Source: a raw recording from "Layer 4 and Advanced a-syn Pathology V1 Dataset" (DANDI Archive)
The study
Alpha-synuclein preformed fibrils, which seed Lewy-like aggregates, were injected into mouse primary visual cortex (V1), and neuronal calcium was imaged there in vivo, in layer 4 at 3-6 months and, in Thy1-jRGECO1a mice, at an advanced stage 11-13 months after injection. The file does not say whether this mouse got fibrils or was a control.

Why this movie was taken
It is one of many recordings made to follow V1 activity, here 11 months after injection in a live Thy1-jRGECO1a mouse. The run is labelled DG, read as drifting gratings; stimulus times are not stored. jRGECO1a is a red calcium indicator in excitatory neurons; it brightens when they fire and does not label aggregates. Left: two-photon fluorescence, fixed contrast. Right: same field, dF/F against each pixel's 30th percentile in this clip, black 0% to white +41%; fine speckle is noise, embossed edges are tissue motion. Imaged at 10 Hz, four raw frames averaged, so 0.4 s per movie frame; 150 frames, 0 to 59.6 s, excerpted from a longer run (raw frames 258-857 of 1500). Frames were rigidly aligned and smoothed in time and space, blurring brief or small events. No scale; orientation may be rotated or mirrored. Not chosen for content, so it may be uneventful.

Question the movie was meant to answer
Which cells or structures in this field change in calcium signal during the visual stimulation run, when, and how often?

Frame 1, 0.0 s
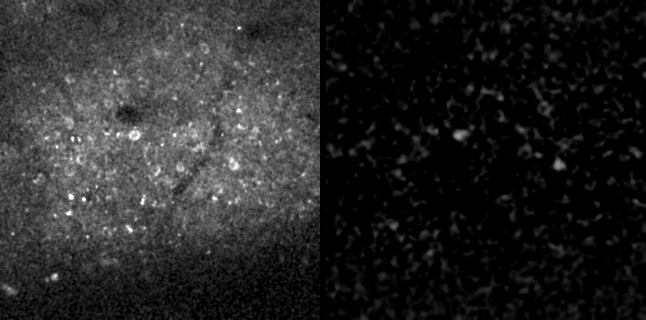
Excitatory neurons of mouse V1 are mostly near baseline here, with two somata already raised in calcium. Their cell bodies appear as small rings because jRGECO1a fills the cytoplasm and largely spares the nucleus. The hazy glow between them is probably unresolved dendrites and axons. The many compact bright dots could be processes cut in cross-section, but jRGECO1a is known to accumulate in lysosomes in Thy1 lines [PMC6181368] and aged neurons carry autofluorescent lipofuscin, so brightness alone does not show activity, or aggregates. The dark oblique band and the dark patch are probably blood vessels, which exclude the indicator.

When a pyramidal cell spikes, calcium enters through voltage-gated channels and binds the sensor; in mouse V1 the signal then halves within about 0.1 to 0.4 s of the last response [PMC6181368, PMC4846379], so a soma that stays bright here for more than about a second is probably still firing. In healthy V1, drifting gratings drive subsets of cells tuned to orientation and direction; the study asks whether long-standing alpha-synuclein pathology alters such activity. This animal's treatment is unknown.

In dF/F, the clearest signals coincide with two bright ring-shaped somata, one beside the dark patch and one across the oblique vessel. Both probably fired recently, although the clip opens mid-run, so their onset and any link to a grating are unknown. The bright dots show no comparable rise, and the remaining faint speckle is within noise.

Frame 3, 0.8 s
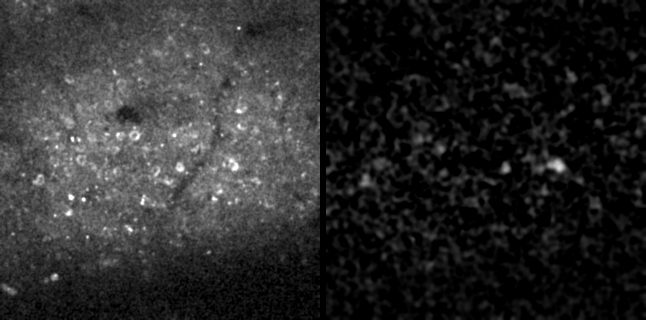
Activity in this patch of V1 is passing between individual neurons rather than rising across the whole population. The soma beside the dark patch is returning to baseline: its dF/F weakens by 0.4 s and is lost in the speckle by 0.8 s, though its ring remains visible. That fall over under a second fits calcium being pumped out and buffered after firing stops.

The soma across the oblique vessel stays raised and strengthens by 0.8 s, so it has probably kept firing, because a single brief burst should already be fading. On the near side of the vessel, a third ring-shaped soma brightens only at 0.8 s, probably the start of a new transient. A fainter rise over a ring-shaped soma at the opposite side of the field is tentative.

The vessel and the static bright dots gain no contrast over these frames, so a shift of focus is an unlikely cause of the new rises. Without stimulus times, this staggering could be different grating tuning or spontaneous firing.

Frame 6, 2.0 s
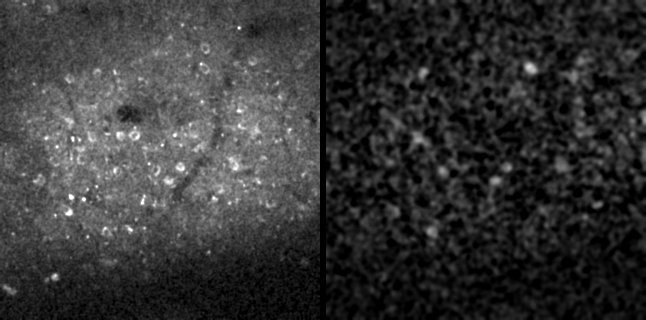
Activity is still passing from cell to cell while the neuropil between the somata brightens. The soma across the oblique vessel fades from its peak at 0.8 s to a weaker signal by 1.6 s, a fall that fits calcium clearance once firing slows. Several cells toward the vessel's upper end brighten at 1.2 s and mostly fade by 2.0 s, while a ring-shaped soma there rises at 1.6 s and is the strongest signal at 2.0 s. Below the dark patch, another soma rises from 1.2 s, peaks near 1.6 s and declines. The near-side soma noted earlier dims and then partly recovers, as its neighbour brightens, which could mean renewed firing.

The field-wide dF/F haze climbs steadily from 0.8 s to about 5% at 2.0 s. It probably reports calcium in many unresolved dendrites and axons, as expected when shared synaptic input builds; in other V1 recordings the neuropil responds to gratings more reliably than neighbouring somata do [PMC5519560]. A focal shift is a poor explanation, because the static dots and the vessel keep their contrast. The somata themselves remain staggered, so synchronous firing is not established.

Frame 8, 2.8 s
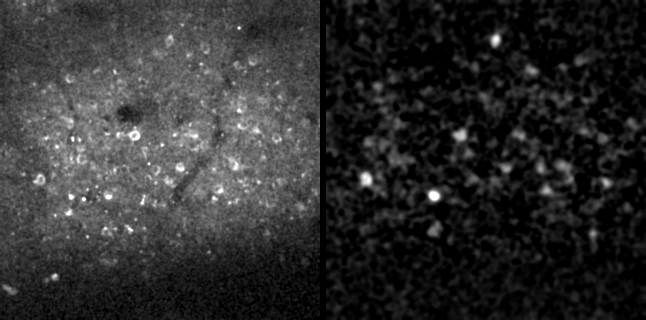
A new and larger subset of V1 neurons is becoming active at nearly the same time, while several of those raised at 2.0 s fade. Three somata begin to rise at 2.4 s and strengthen by 2.8 s: one far from the vessel on the dark patch's side of the field, one below the patch, and one near the field edge beyond the vessel's upper end. Weaker rises join them on both sides of the lower vessel. A rise continuing over two movie frames fits sustained or repeated spiking adding calcium faster than it is cleared.

The soma beside the dark patch, active at the start, clearly rises again at 2.8 s, probably a second transient. Near the vessel, the strongest cell at 2.0 s weakens; the near-side soma peaks at 2.4 s and its neighbour declines.

The field-wide dF/F haze peaked at 2.0 to 2.4 s and is now receding as the somata peak, so shared input to the neuropil seems to have preceded the firing. A grating could supply such input. The static bright dots and the vessel barely change, so these somata, almost invisible at 2.0 s, more likely brightened through calcium than by moving into focus.

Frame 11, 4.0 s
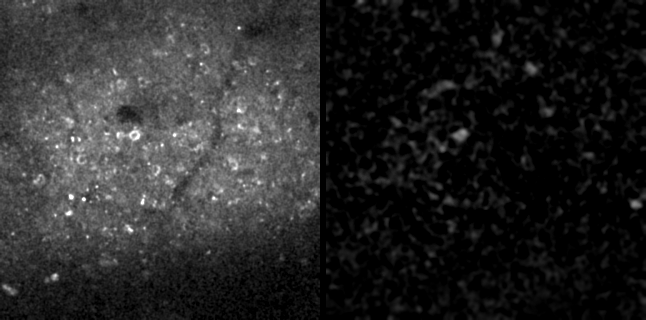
The neurons that rose together by 2.8 s are now falling silent, leaving this patch of V1 mostly near baseline. The soma below the dark patch holds its signal at 3.2 s, dims at 3.6 s and is lost by 4.0 s. The soma far from the vessel and the one near the field edge fade over the same second, as expected when firing stops and calcium is pumped out. The neuropil haze has sunk with them, so the shared drive has probably ended too.

The soma beside the dark patch runs later: its second transient strengthens through 3.2 s, is still high at 3.6 s and weakens by 4.0 s. Its ring stays distinct throughout, so repeated firing is the likeliest explanation here, supporting the earlier reading.

Elsewhere some rings dim while others emerge, including one above the patch beside an elongated, weak dF/F rise. Because jRGECO1a itself brightens the cytoplasm, a ring's visibility follows calcium, and the static dots and vessel show no matching change, so this is probably turnover of activity. A small rise at the field edge across the vessel at 3.6 to 4.0 s could be new activity but remains tentative.

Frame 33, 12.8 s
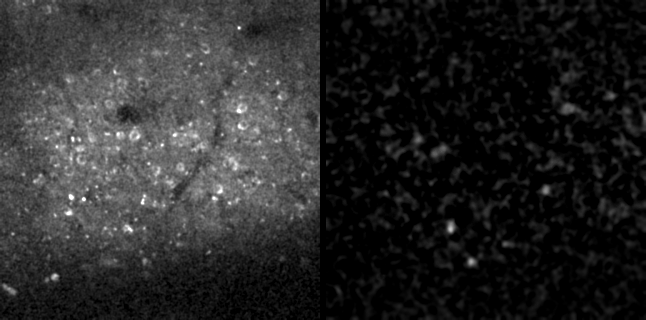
V1 has just answered with another shared burst, the largest so far, and the timing has become regular: somatic activity peaked at 2.8 s, again at 6.8 s and again at 10.8 s, 4 s apart. That spacing suggests a rhythmic external drive, probably the gratings. At 6.8 s the near-side soma, a cell near the field edge beyond the lower vessel, one across the lower vessel and the soma below the dark patch were raised. At 8.4 to 8.8 s, between bursts, only a small set was active, including the left-hand neighbour of the ring-shaped soma by the patch.

By 10.4 s, somata on both sides of the oblique vessel rose together, more joined by 10.8 s, and several stayed bright at 11.2 s. By 12.4 s nearly all had dimmed. The dF/F haze peaked at 6.0 and 10.4 s, each time before the somata, probably reflecting synaptically driven neuropil.

The ring-shaped soma by the dark patch joined later than its neighbour and was still raised at 12.0 s. One soma across the vessel's lower end remains weakly raised at 12.8 s, while two small signals far below the patch are new, beginning at 12.4 s.

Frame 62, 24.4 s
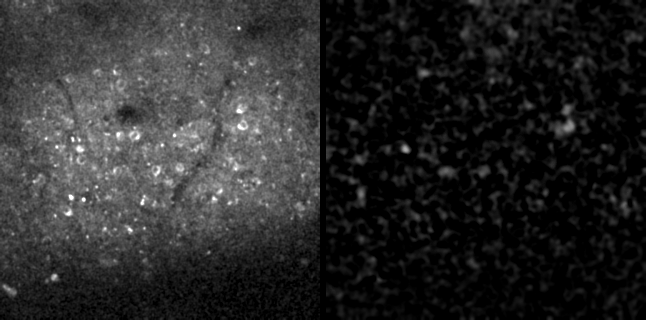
V1 has gone through three more turns of the same 4 s cycle and is again near baseline. Somata peaked near 14.8, 18.8 and 22.8 s, each peak preceded or accompanied by a swell of neuropil haze. At 14.8 s the ring-shaped soma far from the vessel and a cell near the field edge beyond the lower vessel were strongest; at 18.4 s the near-side soma dominated; at 22.8 s cells below the patch and across the vessel's lower end did. Each beat therefore recruits a different subset, as stimuli of changing orientation or direction would.

Other cells fired between these peaks. A cell near the field edge across the vessel was strong at 13.6 s and at 20.0 to 20.8 s, and the left-hand neighbour of the ring-shaped soma by the dark patch stayed high from 19.2 to 21.6 s, probably sustained spiking. A cell immediately beside the near-side soma was bright at 21.2 to 21.6 s.

The ring-shaped soma peaked at 23.2 s, with the 22.8 s group, and showed a faint streak below it, possibly a proximal dendrite. Its neighbour had mostly faded by then, so the two probably receive different drive. By 24.0 s nearly all were quiet. The weak new rise over the pair across the vessel at 24.4 s is probably activity, since the vessels show no change of focus.

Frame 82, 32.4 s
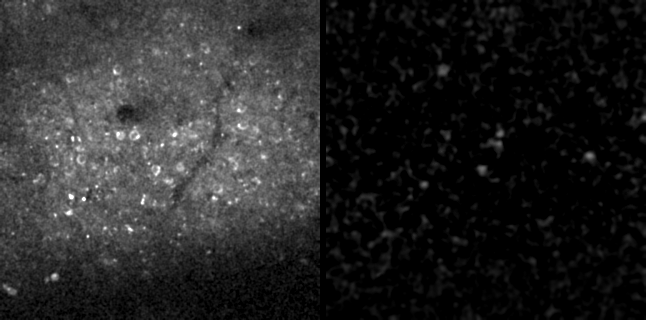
V1 has completed two more turns of the 4 s cycle, one strong and one weak, and is again near baseline. The strong one was led at 25.6 s by the field-edge cell beyond the vessel and a cell left of the dark patch, then peaked at 26.4 to 26.8 s with the near-side soma, the ring-shaped soma far from the vessel and a cell near the field edge beyond the lower vessel. The neuropil haze at 26.4 s matched the highest so far. A soma of the pair across the vessel followed on its own, peaking at 27.6 to 28.0 s.

At 28.8 s the near-side soma and its immediate neighbour were raised again, fading over the next second, and a cell across the vessel peaked at 30.0 s. Another soma nearer the vessel's middle rose at 30.4 s and stayed bright through 31.2 s, which suggests sustained spiking. The cell near the field edge beyond the lower vessel was raised at 28.8 s, undetectable at 29.6 s, then stronger at 30.8 to 31.2 s, two separate bouts of firing.

The haze at 30.0 s was only about half that at 26.4 s, so the drive or its gain probably weakened. By 32.0 s clearance had removed most signals. Weak rises at 32.4 s include the cell that peaked at 30.0 s, perhaps firing again.

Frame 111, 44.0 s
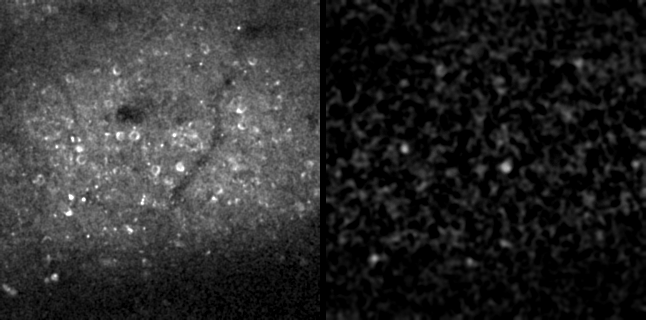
Shared drive has recruited V1 into its broadest synchronous firing so far, at 42.8 to 43.2 s, after two weak turns of the 4 s cycle. At 34.8 s the soma below the dark patch and the ring-shaped soma far from the vessel led a small response; at 38.8 s a cell near the field edge beyond the lower vessel did. The haze stayed low in both, and the near-side soma was almost silent, so drive or cortical gain was probably reduced. At 40.0 s a cell in the far corner and two across the oblique vessel were raised, then faded. The left-hand neighbour of the ring-shaped soma by the dark patch rose at 40.4 to 40.8 s, with no clear rise in the ring itself, which again suggests different drive.

The near-side soma was bright from 40.8 to 41.6 s, waned by 42.4 s, then surged again at 43.2 s, two bouts of firing. Several somata on both sides of the vessel and one below its lower end joined that surge, after the haze had peaked at 42.0 s.

The cells leading at 34.8 s also led at 2.8 s, and the set at 42.8 s resembles that at 10.8 s, both 32 s earlier. V1 may be answering a stimulus sequence that repeats.

By 44.0 s most cells have cleared their calcium; the twice-active soma lingers, and a cell left of the patch is weakly raised.

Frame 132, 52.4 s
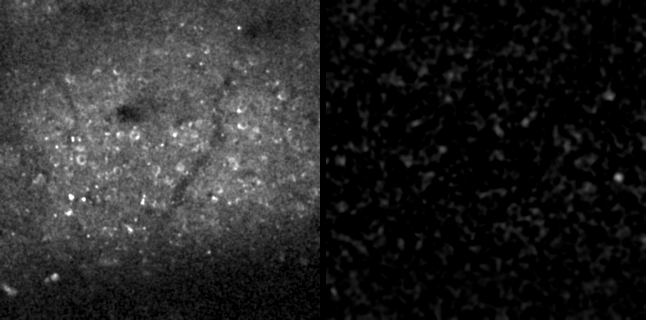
V1 is nearly quiet after two more turns of the 4 s cycle. At 46.8 s the ring-shaped soma far from the vessel, the near-side soma and a cell below the patch rose together, and a cell near the field edge beyond the lower vessel peaked at 47.2 s; the far soma and the field-edge cell had also led 32 s earlier, near 14.8 s.

The next turn was staggered. At 48.4 to 49.2 s the field-edge cell beyond the oblique vessel was strongly raised, alongside a weaker rise at the near-side soma. By 49.6 s a soma above the dark patch and one across the vessel had become the strongest; both held through 50.0 s, halved by 50.4 s and were gone soon after. A soma on the near side of the lower vessel then took over until 50.8 s, with a cell on the vessel's edge. That edge cell had also been raised near 18.8 s, again 32 s earlier, so a repeated response is likelier than tissue displacement.

The dF/F haze peaked at 50.0 s and then collapsed, falling lowest at 51.6 to 52.0 s. The static dots keep their contrast through this fall, so synaptic drive across the neuropil probably waned. Against this quiet, a soma near the field edge beyond the lower vessel begins rising at 52.0 s and is clear at 52.4 s, while the earlier field-edge cell is weakly raised again.

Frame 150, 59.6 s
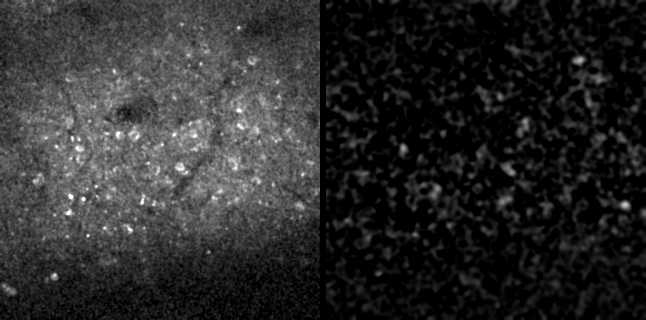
V1 goes through two more turns of the 4 s cycle and the second is ending as the clip closes. The first engaged much of the field. At 53.2 s the near-side soma, the field-edge cell and several others fired strongly; as most of these faded, somata below the dark patch, far from the vessel and across it rose together and peaked at 54.8 s. Cells below the patch had also been strong at 22.8 s, 32 s earlier, supporting a repeating stimulus sequence. Two of them were still raised at 55.6 s and faded by 56.0 s, as the field-edge cell beyond the vessel's upper end rose again.

The dF/F haze then built from 56.8 to 58.0 s, before most somata, as in earlier bursts. This order fits synaptic input spreading through the neuropil before cells spike.

Several somata were strong by 58.4 s: the twice-active soma, its neighbour nearer the vessel's middle, cells across the lower vessel and a ring-shaped soma far from the vessel. The twice-active soma and one beyond the lower vessel were still high at 59.2 s.

By 59.6 s these signals drop together by about half, the same rate as after earlier bursts, so calcium clearance is sufficient explanation. A newly raised ring by the vessel's upper end is tentative, because this last frame is noisier.

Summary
In V1, excitatory neurons sum thalamic and local synaptic input. When they spike, calcium enters and jRGECO1a brightens, then dims within about a second in this smoothed movie. Here the whole patch follows a 4 s cycle. The neuropil haze swells about every 4 s, fifteen times in the minute, and many somata peak in step, at 2.8, 6.8, 10.8 s and so on to 58.8 s. The cycle was strong at 10.8, 18.8, 26.8, 42.8 and 54.8 s and weak from about 30 to 39 s. Different subsets answer each turn, and some cells fire between the peaks. The same mouse's spontaneous run lacks this rhythm, while its other grating run and a grating run in another mouse have it, so the visual stimulus very probably drives it. The haze scales with local indicator brightness, which argues against stray monitor light, and static bright dots keep their contrast, so focus shifts contribute little. Treatment is unknown, so none of this can be assigned to alpha-synuclein pathology.

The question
The movie largely answers this. Ring-shaped somata and the neuropil change; most compact bright dots do not. Counting responses of at least 16% above the local surround, the near-side soma responded in 12 of 15 cycles, a cell near the field edge beyond the lower vessel in 11, the far ring-shaped soma and the soma below the dark patch in 9 each, and the ring-shaped soma by the patch in 6 (near 3, 11, 18, 23, 35 and 55 s). Many cells responded only a few times. About half of all somatic peaks fall within a window of just over 1 s in each cycle. A smaller group, including the field-edge cell across the vessel, tends to peak about 1.5 s earlier. Without stimulus times, grating onset and offset responses cannot be told apart.

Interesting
1. The pattern of responding cells recurs best after 32 s, eight 4 s turns: the soma below the patch led at 2.8 and 34.8 s, and again at 22.8 and 54.8 s. This could be a fixed sequence of eight gratings shown repeatedly. The recurrence is fairly certain, its cause is not; stimulus logs would test it.

2. The haze peaks about 0.4 to 0.8 s before most somata. Afferent or dendritic input may build before cells spike, although early-firing or out-of-focus cells could add to it. Confidence is low to moderate, because the lead is less clear in other grating runs. Faster imaging or an axon-targeted indicator would test it.

3. The ring-shaped soma by the dark patch keeps a late position in the cycle, while its left-hand neighbour follows no fixed one and rose without it near 8, 20 and 41 s. Adjacent cells probably differ in input or tuning; tuning curves would test it.

4. From about 31 to 39 s the near-side soma was nearly silent while the haze swelled only half as much as in the strongest cycles. A change in brain state could lower the gain of the whole patch; running and pupil records would test it.

